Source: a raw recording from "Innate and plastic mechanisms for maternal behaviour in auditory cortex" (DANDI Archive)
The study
Isolated mouse pups emit ultrasonic distress calls, and virgin females can learn to retrieve pups while co-housed with a mother and litter. The authors imaged calcium in excitatory or inhibitory neurons of female auditory cortex during pure tones, pup calls and calls morphed faster or slower, to ask how much sensitivity to calls is innate and how experience and oxytocin shape it.

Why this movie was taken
It is one of many recordings, from a control set testing the effect of hearing calls under the microscope on three consecutive days without co-housing. Mouse NV119 (C57BL/6) is a pup-naive virgin female, here on day 2. Three prototypical calls (71b, j6a, 61f in the file label), meaning calls with the most common interval between syllables, were played; sound times are not stored. One grey panel shows in vivo two-photon imaging of a calcium indicator (type not recorded) in excitatory neurons; cells brighten as calcium rises with firing. The clip covers 58.62 s late in the recording (raw frames 981-1214 of 1220, 3.9 per second), as a running mean of 5 frames (1.3 s) with slight smoothing, which blurs fast onsets. Fine flicker is photon noise. Motion and bleaching are uncorrected; contrast is fixed; scale is unknown.

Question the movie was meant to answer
Which excitatory neurons, if any, change in calcium while prototypical pup calls are played, and when?

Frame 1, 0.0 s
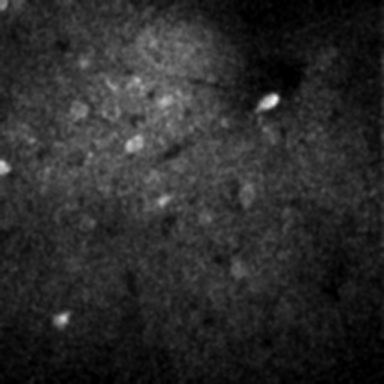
Excitatory neurons of the auditory cortex sit here in a mesh of axons and dendrites, the neuropil, whose own indicator gives the diffuse glow between cell bodies. Sound reaches these cells through thalamic and local cortical synapses; when one fires, calcium enters through voltage-gated channels and the indicator brightens, then fades over a second or so as calcium is pumped out. In other work, cortical responses to calls are often sparse and held short by local inhibition, so only a few cells may answer any one call. The experiment asks whether a female without pup experience responds to calls of typical rhythm.

At this moment most neurons appear to be near resting calcium: several are faint discs or rings, the rings fitting indicator kept out of the nucleus, and they barely exceed the neuropil. A few somata are much brighter, notably a teardrop-shaped cell with a tapering process, beside a dark zone that is probably a vessel or its shadow. One frame cannot separate firing from heavy indicator expression or poor health; a steady level later would favour the latter two. The narrow dark gaps are probably blood vessels, which carry no indicator.

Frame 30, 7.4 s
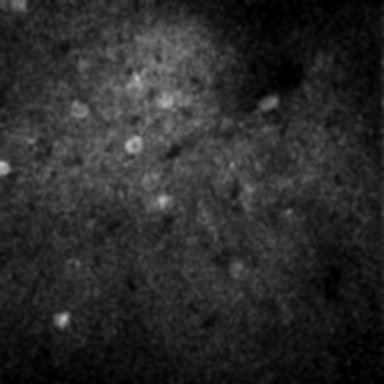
Four excitatory neurons fire within about a second of one another, so activity here is sparse but not limited to one cell. The upper-left ring cell leads: it is slightly brighter by 1.3 s, climbs steeply after 2.6 s, peaks near 3.6 s and is back close to its starting level by 6-7 s, as a short burst of spikes followed by calcium clearance would give. From about 3.3 s the teardrop cell, the lower-left cell and a cell cut off by the upper-left corner brighten together, peak at 4.4-4.6 s and then fade over a few seconds.

The teardrop and lower-left cells dim steadily before this, so they probably enter the clip still clearing calcium from earlier firing. The central neuron and the neuropil stay within a few percent of their level and the dark vessel gaps keep their place, so movement of the tissue through focus explains these rises poorly. A small soma just above the ring cell also brightens briefly near 1.5 s. Without sound times, the near-coincidence could be a shared input such as a call, or chance.

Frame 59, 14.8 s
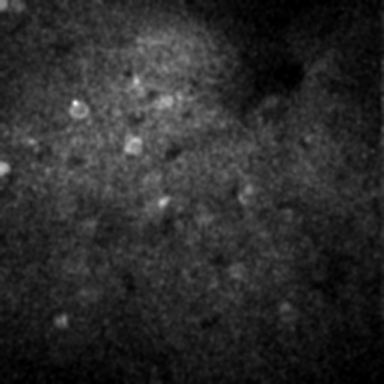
Excitatory neurons fire at different times here rather than as one population. At the upper-left ring cell, a compact spot on the upper edge brightens from about 8 s, peaks near 9.2 s and fades, gone by 13.6 s, while the soma itself rises only slightly. The spot then returns at 14.8 s together with a brighter ring. That shared rise suggests it belongs to this cell, perhaps a proximal dendrite, where a small volume lets calcium climb steeply; a crossing process is also possible. The repeated activity fits either recurring calls or spontaneous bursts.

The lower-left cell fires again and peaks near 8.5 s, then decays. A lower-right neuron, barely visible before, appears at 11.3 s, peaks near 12.3 s and fades, probably one brief burst, and part of a cell at the extreme upper-left corner peaks within the same second.

The teardrop cell dims smoothly until it nearly disappears. Its fall follows the gradual curve of calcium clearance after its earlier burst while the central neuron stays level, so decay explains it without a loss of focus.

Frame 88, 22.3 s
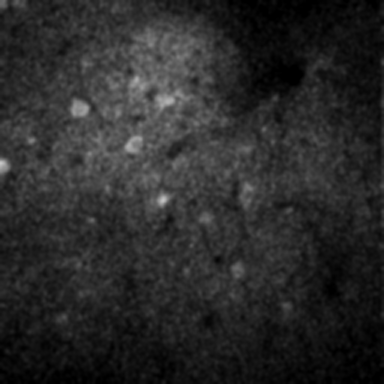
The upper-left ring cell fires two strong bursts, the largest calcium signals yet from this neuron. The rise begun at 14.8 s reaches a bright peak near 16 s and fades by 18.4 s; calcium then jumps again to a second peak near 19.7 s and declines through 22.3 s. Each rise takes about a second, which the averaging could produce from an abrupt onset, and each decay two or more, as expected when spikes load calcium quickly and pumps clear it slowly. The central neuron stays nearly level through both peaks, so a focus change is unlikely to explain them.

The upper-edge spot merges with the bright soma near 16 s, and a thin process leaves that side at 17.4 s, supporting a proximal dendrite. In both bursts the cytoplasmic ring brightens ahead of the nucleus, then the nucleus matches it as the cell dims. Calcium probably reaches the nucleus too, as it can in other neurons [PMC1950097], though cytoplasm blurred in from above and below could add to the filled centre.

The lower-left cell dims, partly recovers near 17.4 s, then fades nearly into the neuropil. Repeated calls could drive the ring cell, but spontaneous bursting fits equally well.

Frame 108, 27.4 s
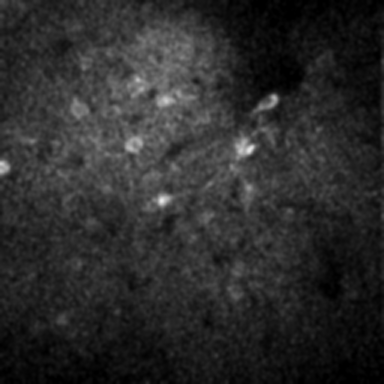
A star-shaped neuron below the dark zone probably fires. It begins to brighten near 26.5 s and is among the brightest cells by 27.4 s, with thin processes, probably dendrites, extending from or passing near it. The teardrop cell rises again from its faint resting level over the same second, with a dark nucleus inside a brighter rim, as a cell would look when calcium fills the cytoplasm first. The central neuron stays level and the resting somata and vessel gaps keep their place within a fraction of a cell, so calcium entry into two neurons explains this better than tissue moving through focus. A slight sideways shift does occur near 26.6 s, so a small contribution from movement remains possible.

Before this, an oval neuron below the star-shaped cell brightens weakly by 24.1 s, peaks near 24.5 s and fades by 26.6 s, probably a brief burst. The upper-left ring cell keeps dimming to its resting level without another burst, consistent with calcium clearance. The near-coincidence of the star-shaped and teardrop cells could reflect shared input or chance.

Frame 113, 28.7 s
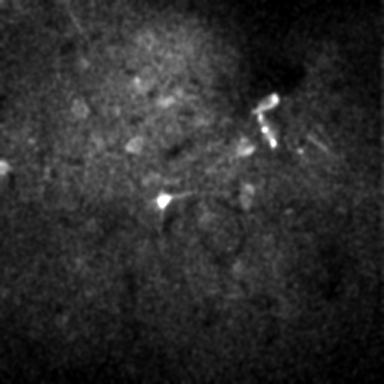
Calcium probably rises in several neurons and processes within about a second, following the star-shaped cell. The triangular neuron below the central one climbs steeply from 27.6 s and becomes one of the brightest in view, with one process extending sideways and another downward, probably dendrites of a pyramidal cell filling with calcium. The teardrop cell keeps rising, and a beaded process below it goes from barely visible to very bright. A spot and thin neurites to the right of it, and another neurite at the upper left, brighten in the same second. The star-shaped cell is already just past its peak.

The central neuron and the neuropil stay nearly level, and no resting soma disappears as these appear, so a shift of the imaged plane is a weak explanation for the group; a small one may add to the fine neurites. The ramp is nearly even, as the running mean would make of abrupt onsets. The beaded process meets the teardrop's tapering tip and may be its neurite, but a crossing fibre is possible. The upper-left ring cell shows no new burst. Shared input, such as a call, or a spontaneous event could recruit such a cluster.

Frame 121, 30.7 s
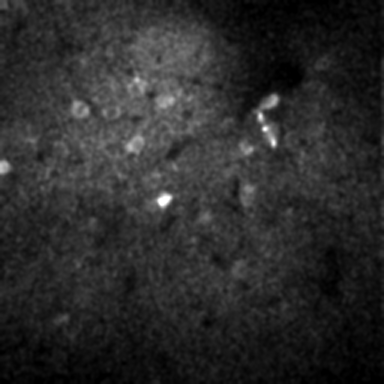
Most of the neurons that fired near 28 s are now clearing calcium, each at its own pace. The star-shaped cell fades gradually, with a decay time of about 3 s, and its thin processes drop below the neuropil first because they hold least indicator. The teardrop and beaded process peak near 29 s and then dim, and the fine neurites at the upper left and right fade by about 30.5 s. The triangular neuron's sideways process disappears by 29.4 s while its soma stays very bright. Display saturation hides part of that soma's fall, and continued spiking or slow clearance could both hold it up.

The upper-left ring cell brightens from about 29.9 s, its cytoplasmic ring ahead of its dark nucleus, and is still rising at 30.7 s. This is probably the start of a small burst, since the central neuron and neuropil stay level. A small ring-shaped neighbour also becomes clearer, so a slight change of focus may contribute. The staggered peaks and separate decays suit calcium in individual cells better than one passage of the tissue through the focal plane.

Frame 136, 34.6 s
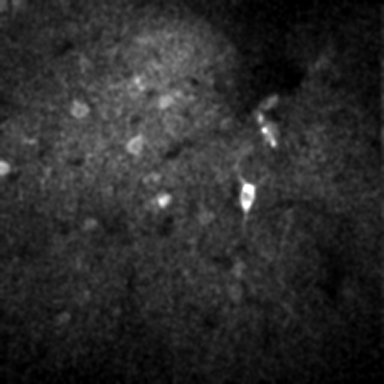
The oval neuron below the star-shaped cell probably fires a strong burst. Its soma stays faint until about 33.8 s, then by 34.6 s rivals the brightest cells in the field, with a darker nucleus and processes extending from both ends, probably proximal dendrites. The soma was already visible in the same place and the central neuron changes little, so calcium entry explains the jump far better than focus. Slow decay with the outline intact would confirm firing.

The upper-left ring cell has two small transients, peaking near 31.2 and 33.3 s, and is nearly back to rest by 34.6 s; its cytoplasmic ring is clearest at each peak, as calcium entry would make it. The beaded process rises again to a second peak near 33.5 s while the teardrop cell goes on fading beside it. One shift in depth would not easily produce opposite changes in neighbours, so the process probably has its own calcium signal. A faint lower-right soma also brightens briefly near 33 s.

The triangular soma fades gradually over these four seconds, which fits slow calcium clearance and argues against constant heavy expression. The star-shaped cell sinks into the neuropil.

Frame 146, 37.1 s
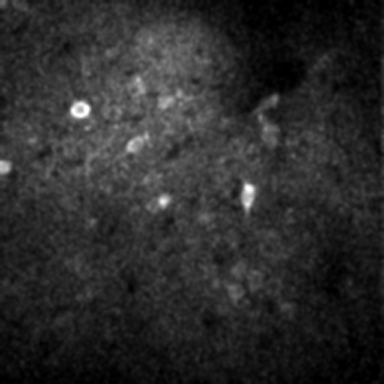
The upper-left ring cell fires what is probably a strong burst. It stays close to its earlier level until about 36.4 s, then by 37.1 s becomes the brightest cell in view, with calcium indicator filling a ring of cytoplasm around a dark nucleus. The soma was already visible in the same place and the central neuron barely changes, so calcium entry explains the jump far better than refocusing. A fall over the next seconds would confirm it. A lower-right soma and the teardrop cell begin to rise from about 36.6 s, so other neurons may be joining.

The oval neuron brightens further to about 35.1-35.3 s, then dims steadily through 37.1 s with its soma still well defined. This decay supports a burst that began near 34 s, and its fine processes fade first, as thin dendrites holding little indicator should. The beaded process declines smoothly too, which fits calcium clearance, and as it fades a faint soma shows behind its lower end.

The oval and ring cells' bursts begin about two to three seconds apart. Without sound times, neither can be assigned to a call.

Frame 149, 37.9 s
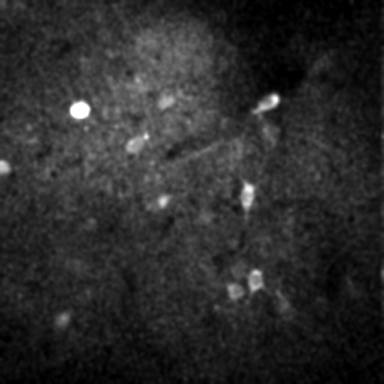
A cluster of excitatory neurons fires almost together. The upper-left ring cell is still taking up calcium, and within the same second the teardrop cell, the lower-left soma and two lower-right somata rise steeply, with a fainter lower-right neighbour joining weakly. This is more coincidence than independent firing at the cells' own rates would be expected to give, so a shared input is plausible: a call, a spontaneous network event or the animal's own movement. Without sound times these cannot be separated.

Refocusing is a poor explanation for the group, because the rises occur at scattered places while the central neuron's soma, the neuropil and other resting somata stay nearly level and none disappears. A thin neurite beside the central dark gap and a compact spot on the central neuron's edge also brighten; both are probably active processes, though a slight shift of focus could help reveal them.

The ring cell's dark nucleus shrinks at 37.4 s and is lost by 37.6 s. Calcium can enter the nucleus in other neurons [PMC1950097], but blurred cytoplasm and display saturation could also hide it. The oval neuron fades slightly, consistent with calcium clearance.

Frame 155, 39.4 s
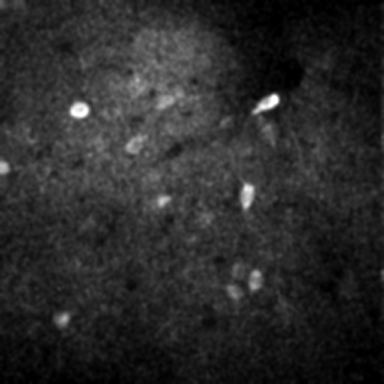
The upper-left ring cell begins to clear the calcium from its burst. Its soma stays a uniformly bright disc to about 38.7 s, then a slightly dimmer centre returns from 38.9 s and the rim also starts to fall, although it remains very bright at 39.4 s. Falling calcium lifting the cell out of display saturation explains this.

The other members of the cluster pass their peaks at slightly different times, as separately decaying transients would. The lower-right somata peak near 38.4 s and dim, the teardrop cell peaks near 38.9 s, saturated through most of its soma, and just begins to fall by 39.4 s, and the lower-left cell climbs again. The oval neuron makes a small second rise near 38.5 s on top of its decay, so it probably spikes too.

The thin neurite beside the central dark gap and the compact spot on the central neuron's edge fade away by 39.4 s. Both last little more than a second, as brief calcium signals in small processes can, although a slight focus change could contribute. The central neuron itself stays near its usual level, and most somata still do not join, so this is a cluster rather than a population-wide response.

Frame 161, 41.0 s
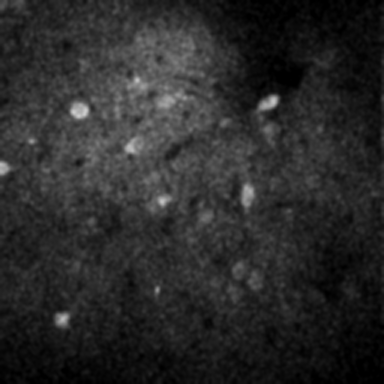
The cluster of neurons that fired near 38 s is clearing calcium. The upper-left ring cell, still very bright at 39.4 s, dims steadily to a moderate level by 41.0 s, and its rim falls with its centre, the pattern expected of calcium removal by pumps. The soma becomes an even disc rather than a dim ring. Its earlier bursts ended the same way, so calcium in the nucleus, slow to leave or measured through more indicator there, is a likelier reason than a chance change of depth; blurred cytoplasm could contribute.

The teardrop cell falls smoothly, with a decay time of nearly 4 s, and the oval neuron and lower-right somata dim over the same interval. This decay while the central neuron stays near its usual level supports real bursts in all of them.

The lower-left soma is the exception: it rises to a second peak near 40.4 s, probably by firing again, and is only beginning to dim. A single bright point emerges from the neuropil in the lower field by about 40.7 s, probably a neurite cut across and briefly filled with calcium. The differing directions suit separate cells better than a general loss of light.

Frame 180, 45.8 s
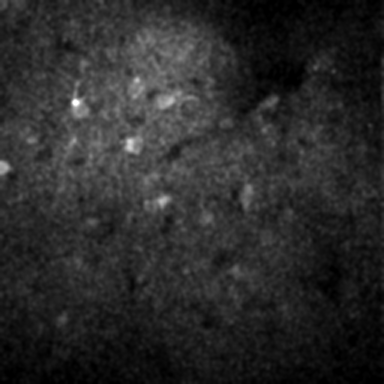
The upper-left ring cell finishes clearing the calcium from its burst, then calcium probably rises in a process at its edge. Its soma dims steadily to about 45 s, rim and centre together, so calcium clearance explains the fall.

From about 45 s a compact spot brightens on the soma's upper edge, saturated by 45.8 s and with a thin process leading away from it, while the soma itself hardly brightens. It lies where the spot near 9 and 15 s did, so the same structure is active again. A proximal dendrite filling with calcium could do this, since its small volume loads steeply, but its ability to light up almost without the soma also fits a neighbouring fibre. An arc-shaped rim emerges beside an upper soma and the central neuron changes outline, so other processes may be active or a slight depth shift may contribute. A rise in the soma next would support a new burst.

The teardrop, oval, lower-left and lower-right cells fade gradually while the central neuron stays bright, which fits calcium decay after the shared event near 38 s rather than bleaching. The bright point in the lower field peaks near 41.5 s and vanishes within about two seconds.

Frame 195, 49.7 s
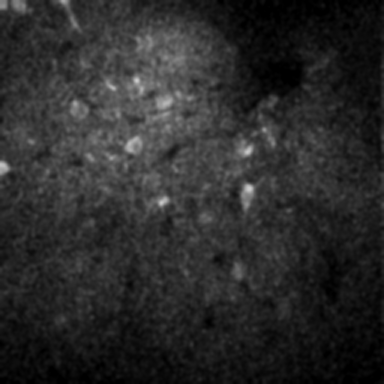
Calcium signals pass through several cells and processes in turn. The upper-left ring cell does not fire the burst that its bright edge spot might have heralded: the spot peaks near 46.2 s, is still bright at 47.6 s, fades through 48.4 s and is gone by 49.7 s, while the soma rises very little. A neighbouring fibre, or calcium confined to a dendrite, fits best, and the slow fade looks like clearance.

Cells at the upper-left corner brighten from about 47.5 s and peak at 48.4-49.1 s. Short neurites beside the upper somata peak over the same second and mostly fade by 49.7 s, as a process at the upper left brightens. The star-shaped cell with its neurites then begins to rise from about 49 s, and the oval neuron brightens modestly into a crisp, tapered soma by 49.7 s. The star-shaped cell fills the same outline as near 27.4 s, as a neuron firing a second time would.

The central neuron and neuropil stay level while these peaks follow one another, which suits separate calcium signals better than one movement of the plane, though a small shift could sharpen the fine neurites.

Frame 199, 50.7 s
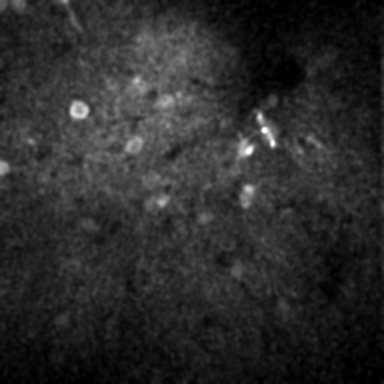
The star-shaped cell and the beaded process are firing again, and the upper-left ring cell joins them with a new burst. The star-shaped cell climbs to a peak near 50.4 s, and the beaded process below the teardrop brightens steeply from 49.9 s, with a thin neurite briefly visible between them. Neurites to their right brighten in step, as they did near 28 s, so these processes probably share an input or belong to the same cells. The teardrop cell stays dark this time, which makes the beaded process less likely to be simply its neurite.

The ring cell stays near its earlier level until about 50.2 s, brightens by 50.4 s and is a strong, complete ring by 50.7 s, with calcium indicator in the cytoplasm around a dimmer nucleus. It was already visible in place and the central neuron changes little, so calcium entry explains the rise better than focus. The burst comes well after the bright edge spot faded, so that spot is unlikely to have been its start.

The oval neuron holds its modest brightness and loses some of its smooth outline, so a burst in it near 49.7 s remains uncertain.

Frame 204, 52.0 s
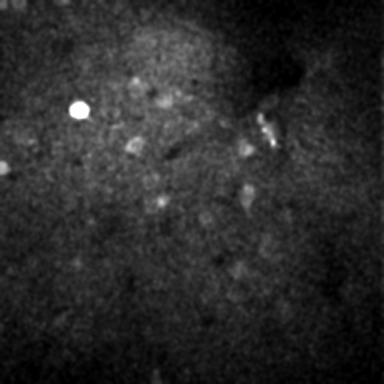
The upper-left ring cell is firing strongly, and this burst takes calcium beyond what the display can show, as the one near 38 s did. Its cytoplasmic ring brightens through 50.9 s, the nucleus nearly disappears by 51.2 s, and the soma is a uniform saturated disc from 51.5 s, with no decay visible by 52.0 s. Its size and position hold steady and the central neuron stays nearly level, so calcium entry fits far better than refocusing. The running mean could spread an abrupt onset over this long a rise, and saturation hides the true peak. A faint process at its lower edge near 51.5 s may be a dendrite.

The star-shaped cell and beaded process, which rose about a second before the ring cell, are now past their peaks and dim together, and the neurites to their right and at the upper left fade with them. Gradual decline after a steep rise is what calcium clearance gives, so all of these probably fired or carried spikes within about two seconds. The oval neuron shows its tapered outline yet is dimmer than at 49.7 s, which modestly strengthens the case that it fired then.

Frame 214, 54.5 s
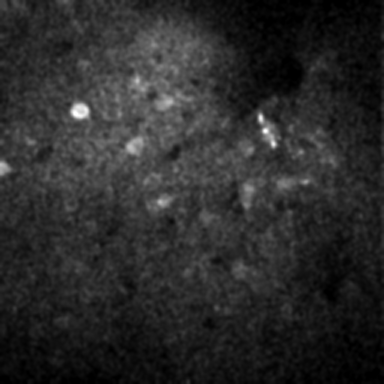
The upper-left ring cell is probably starting to clear the calcium from its large burst. Its soma stays saturated to about 53.2 s, its bright disc shrinks slightly by 54.0 s, and by 54.5 s the centre and the rim are both dimmer in the same place. That fits pumps removing calcium after spiking slows or stops, as after its earlier bursts. Saturation hid the early fall. The star-shaped cell and the oval neuron go on fading.

A sideways neurite beside the oval neuron brightens from about 53.5 s, with other fine processes to the right. The same neurite showed briefly near 5 s, so it is probably a process with recurring calcium signals. The beaded process dims until 54.0 s, then jumps to very bright by 54.5 s. Its neighbours on both sides, the teardrop and star-shaped cells, hardly change, so calcium entry into the process explains the jump better than refocusing. Its outline matches its bright phases near 29 and 51 s.

The resting texture shifts by a fraction of a cell here, so a small movement may contribute to the fine neurites. The central neuron keeps its level.

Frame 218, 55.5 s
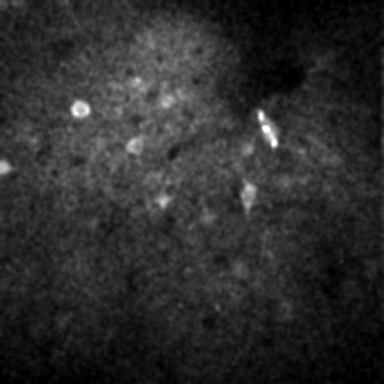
The oval neuron is probably starting a new burst. Its soma stays dim and almost unchanged until 55.3 s, then brightens by 55.5 s into a crisp, tapered body in the same place, while the central neuron stays nearly level. Calcium entry explains so late and local a jump better than refocusing. A further rise, then decay with that outline kept, would confirm firing.

The beaded process keeps brightening to a peak near 55.5 s, and the gaps between its beads fill in, while the sideways neurite near the oval cell fades. Their separate timing suits calcium entry into the process better than one shared depth shift.

The upper-left ring cell dims until about 55.3 s as it clears calcium. By 55.5 s its rim stands out again around a dimmer nucleus. At the start of its earlier bursts the cytoplasm brightened ahead of the nucleus in the same way, so this is probably the onset of another burst, beginning with the oval neuron's. It has not returned to rest since the last one, so calcium is still high.

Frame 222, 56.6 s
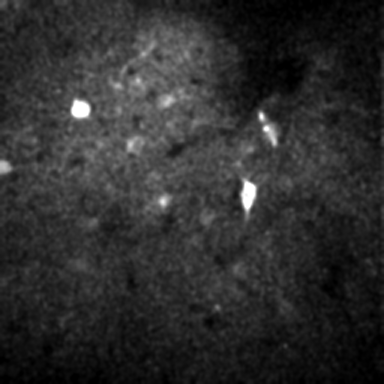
The oval neuron is very probably firing a strong burst, which supports the onset suggested at 55.5 s. Its soma brightens in every frame and is almost fully saturated by 56.6 s, while keeping the same tapered outline and place. Calcium entry explains this better than refocusing, and the steady ramp is what the running mean would make of an abrupt onset.

The upper-left ring cell fires again before clearing its earlier calcium. Its rim thickens by 56.1 s, its nucleus is lost in a saturated disc by 56.3 s, and its upper edge, where the bright spot appeared before, bulges as calcium rises there too. The two neurons rise within the same second, unlike their staggered bursts near 34-37 s. The triangular neuron makes a small rise near 56.3 s. A shared input such as a call could do this, but so could coincidence, and most other somata do not join.

The beaded process passes its peak and dims, probably by calcium clearance, while a curved neurite emerges among the upper somata. The resting texture is slightly less steady here, so a small depth shift may help reveal that neurite.

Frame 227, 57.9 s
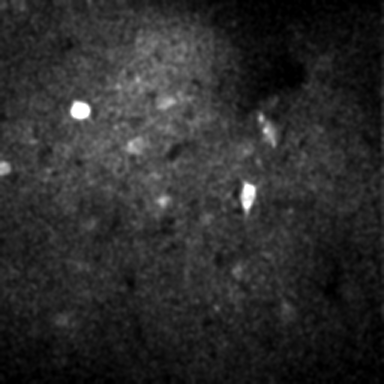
The oval neuron and the upper-left ring cell both hold high calcium after rising together, and the oval neuron may be just beginning to clear it. Its soma is almost fully saturated until about 57.3 s, then a slightly dimmer patch opens in its lower half by 57.6-57.9 s while the tapered outline persists. That fits early decay after a burst, though saturation hides most of any fall and a small depth shift could do the same. The ring cell remains a uniform saturated disc, so continued spiking and hidden early clearance cannot be told apart.

The beaded process dims steadily through the interval, as it did after its earlier peaks, so calcium clearance is the simplest explanation. The curved neurite among the upper somata disappears by about 57.3 s, a signal as brief as those of other fine processes here. The tissue may also be moving slightly, which could affect such thin structures more than the somata.

The lower-left cell and a lower-right cell begin to brighten faintly, but no other soma joins with a strong rise. Two cells sharing a burst could reflect a call or chance; without sound times, this does not establish a call response.

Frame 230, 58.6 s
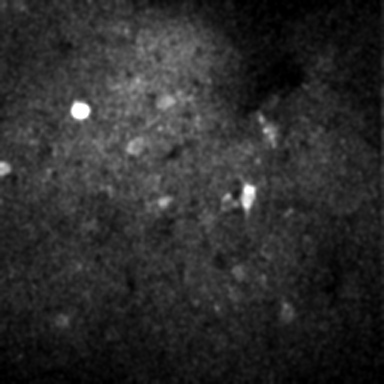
The oval neuron is probably clearing the calcium from its burst. Its soma loses saturation to 58.6 s, first in the lower half and then around the middle, while the tapered outline stays in place. This strengthens the decay suggested at 57.9 s. The upper-left ring cell stays a saturated disc more than two seconds after its latest rise, so calcium remains high, from continued spiking or slow clearance that saturation hides.

A small, arc-shaped structure, probably the edge of a soma or a process, brightens beside the oval neuron from about 58 s. The lower-left cell and a lower-right soma also rise modestly above their resting level, while the beaded process keeps fading. These may be the first signs of weak firing in a few cells. The tissue is a little less steady in these last seconds than before, so a small shift in depth could add to any of these changes, including the oval neuron's fall.

The clip ends with two strongly active neurons and no population-wide response. Without sound times, neither can be tied to a pup call.

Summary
In auditory cortex, sound-driven or spontaneous spikes let calcium into excitatory neurons through voltage-gated channels. The indicator brightens, then fades as pumps clear the calcium. In this movie about a dozen cells and several processes show transients, each rising in about a second and fading over several, while most somata and the neuropil stay level. The upper-left ring cell is the most active: it fires near 3.6, 15.9 and 19.7 s, weakly near 31 and 33 s, strongly from 36.5 and 50.2 s, and again from about 55.5 s to the end. The oval neuron fires from about 34 and 55.5 s, perhaps also near 24.5 and 49.7 s.

Other cells fire in small groups. The teardrop, lower-left and corner cells rise with the ring cell at 3-5 s. The star-shaped, teardrop and triangular cells and the beaded process follow one another at 27-29 s. The ring, teardrop, lower-left and lower-right cells rise almost together at 37-38 s, and the star-shaped cell, beaded process and ring cell at 49-51 s. The resting texture and vessel gaps shift by less than a pixel or so, and the central neuron stays level, so tissue movement explains little of this, though slight movement is possible near 26.5, 38 and 54-58 s. No population-wide rise appears.

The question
The movie answers this partly. It shows which neurons change in calcium, but not whether calls cause the changes. The best supported are the ring cell (bursts at 3.6, 15.9, 19.7, 37, 51 and 56 s) and the oval neuron (34.6-37.1 and 55.5-58.6 s). The teardrop cell (4.4, 29 and 38.9 s), lower-left cell (4.6, 8.5 and 40.4 s), star-shaped cell (27.6 and 50.4 s), triangular neuron (28.7 s), two lower-right somata (38.4 s) and another (12.3 s) are also convincing, because each rises and decays in place while the central neuron is steady. In another recording of this field the same day, with typical and atypical calls, the ring cell, oval neuron, teardrop cell and beaded process are again active, so they are simply active structures and their firing here need not be specific to typical calls. Without sound times or silent controls, call responses cannot be separated from spontaneous firing, and sparse activity alone says nothing about innate sensitivity or day-2 experience. Sparse responses are expected in any case: in awake rats, sounds strongly drive under 5% of auditory cortical neurons at any instant [PMC2214813].

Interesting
1. At 37-38 s the ring, teardrop, lower-left and three lower-right cells start to rise within about a second, more than independently shifted onsets of the same structures usually give. They may share an input, such as a call, or a spontaneous network event. Confidence is moderate that they coincide and low about why. The groups do not recur at a period that stands out from chance. Aligning raw traces to sound times, with silent trials, would test it.

2. The ring cell's cytoplasm brightens ahead of its nucleus in its strong bursts, and the centre is as bright as the rim while the cell dims. Calcium may reach and linger in the nucleus, where it can influence gene expression; it does cross the nuclear envelope in hippocampal neurons, but without a measurable delay there [PMC1950097]. Blurred cytoplasm and saturation could contribute. Faster, unsaturated imaging with a nuclear marker would help.

3. The beaded process brightens near 29, 33.5, 51 and 55.5 s, but the teardrop cell it touches joins only the first and fires at 4.4 and 38.9 s without it. The process probably belongs to another neuron or carries its own signals. Its beads could be varicosities or injury. Confidence is moderate that the two act independently; a depth stack and single-cell labelling could trace it.

